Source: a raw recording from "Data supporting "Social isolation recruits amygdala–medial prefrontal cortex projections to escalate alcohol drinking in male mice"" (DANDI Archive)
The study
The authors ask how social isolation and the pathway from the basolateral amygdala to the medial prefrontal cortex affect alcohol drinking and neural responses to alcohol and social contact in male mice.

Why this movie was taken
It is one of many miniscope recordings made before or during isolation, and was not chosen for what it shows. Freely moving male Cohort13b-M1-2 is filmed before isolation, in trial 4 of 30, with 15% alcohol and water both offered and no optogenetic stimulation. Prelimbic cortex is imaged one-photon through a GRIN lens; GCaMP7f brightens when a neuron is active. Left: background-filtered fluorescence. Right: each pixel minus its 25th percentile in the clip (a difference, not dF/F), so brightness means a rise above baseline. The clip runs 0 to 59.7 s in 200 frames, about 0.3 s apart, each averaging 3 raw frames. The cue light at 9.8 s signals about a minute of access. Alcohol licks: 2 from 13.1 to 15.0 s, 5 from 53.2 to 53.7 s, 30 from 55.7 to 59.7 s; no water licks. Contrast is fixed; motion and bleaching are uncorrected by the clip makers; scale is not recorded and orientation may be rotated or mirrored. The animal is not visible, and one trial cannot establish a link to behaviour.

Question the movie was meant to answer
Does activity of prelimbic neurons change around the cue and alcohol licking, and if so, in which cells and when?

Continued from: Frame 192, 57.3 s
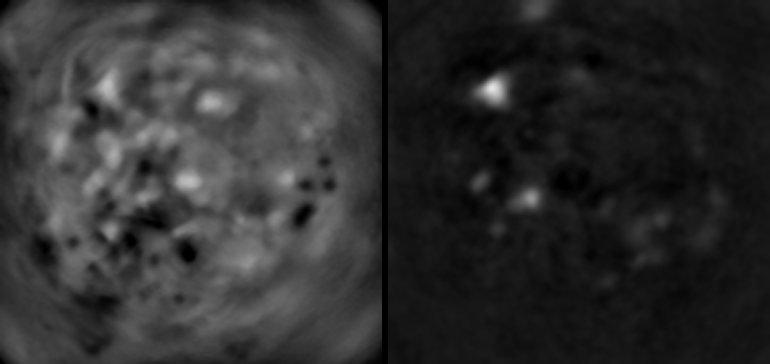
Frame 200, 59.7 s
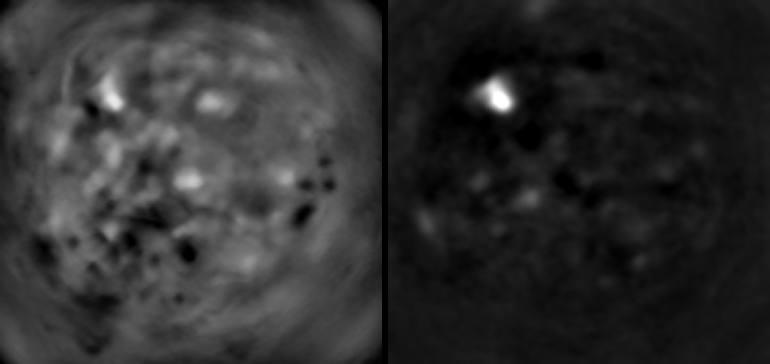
As alcohol licking continues, two adjoining prelimbic neurons fire in overlapping sequence within what looked like one dominant cell. The first keeps brightening to about 58.5 s and then eases by roughly a fifth, while the second, on the side facing the centre and joining since 57.0 s, climbs through the end and is the brightest part by 59.1 to 59.4 s. They are almost certainly separate: the second side fired alone, with the same outline, at 9 to 10 s, before the cue. That makes a soma with a thick dendrite unlikely, and other sources stay in place, which argues against tissue motion.

The central cell's neighbour and the neuron beyond the fork keep fading, and the lens-margin source weakens despite ongoing licks. A faint source near another lens edge becomes clear only at 59.7 s. Dark areas close to the bright pair are expected from background filtering, and those at the central and edge cells fit rest below a percentile baseline; neither shows inhibition.

The pair is a candidate lick-related response, possibly to taste or ingestion, but the first cell began before this bout and the second has fired without licks. With activity turning over throughout the trial, repeated trials are needed to separate licking from chance.

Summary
Prelimbic cortex is a recurrent excitatory network restrained by interneurons. In this trial it works through a small, changing set of active neurons, with no lasting network-wide rise, and many of the same cells return in different combinations. Firing lets in calcium that brightens GCaMP7f; clearance dims it over seconds. Before the cue, the central and edge cells quiet while others burst (5.4 s) or build up (7.8 to 8.7 s). After the cue, the central cell climbs from 11.4 s, before the first lick, and three more sources appear near 15 s. Without licks, onsets cluster near 17 and 20 s, the central cell fires again from 21.6 s, and the 5.4 s cell and two neighbours are recruited in sequence (30.9 to 36.9 s). Lens-edge, diffuse and edge-cell bouts follow (37.8 to 41 s), then the cluster's first cell reactivates (45 to 47 s). The central cell's neighbour (47 s) and the central cell (50 s) fire before licking resumes. Three sources rise around the five-lick bout. During the final bout, an adjoining pair dominates while earlier cells fade. Shared drive, local inhibition and each cell's own inputs probably combine, but the movie cannot separate them.

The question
Partly. Activity changes around the cue and licks, but a specific link is not shown. Summed onset activity after the cue and during each lick bout stays within the range of equally long stretches elsewhere in the clip. The central cell rises from 11.4 s, after the cue and before the first lick, yet it is also active at 0 s and rises at 21.6 and 50 s. Three sources emerge near 15 s, between isolated licks; at least two fire again without licks. At the five-lick bout, the central cell's neighbour and the neuron beyond the fork rise, but both had equally abrupt bouts far from licks. Two cells have their only clear bout near licking and are the better candidates: a compact cell from about 53.1 s, which fades in the next bout, and the first of the final pair, which begins at 54.3 s, between bouts. Its partner joins from 57.0 s but also fired at 9 to 10 s, before the cue. In one trial of the same animal during isolation, without alcohol licks, new onsets were about as frequent as here.

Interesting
1. Adjacent cells fire in staggered order and regroup. The 5.4 s cell rises with the same broad patch at 5.4, 30.3 and 45.0 s, yet without it near 17 s. Common input to a loose ensemble, or local excitation, could explain this. Confidence is high that cells are re-used, low for a true ensemble, since the pairing does not clearly exceed chance across all pairs. Two-photon imaging, single-cell stimulation and many trials would test it.

2. Sites of active cells fall below baseline while others fire, but this is weak evidence for lateral inhibition. The baseline is each site's 25th percentile, so often-active cells drop below it at rest, and filtering darkens a ring around bright cells. The central cell sits at nearly the same floor at 38 to 49 s and after 56 s, although different cells are bright. Raw traces with neuropil correction, then interneuron silencing, could test for inhibition.

3. Single cells fire in repeated bouts lasting seconds: the central cell from 11.4, 21.6 and 50 s, the edge cell near 17, 20, 24, 36 and 40 s. Persistent input or intrinsic excitability could sustain them. Confidence is high for recurrence, low for cause. Compare bouts across trials with tracked behaviour, then record spikes.

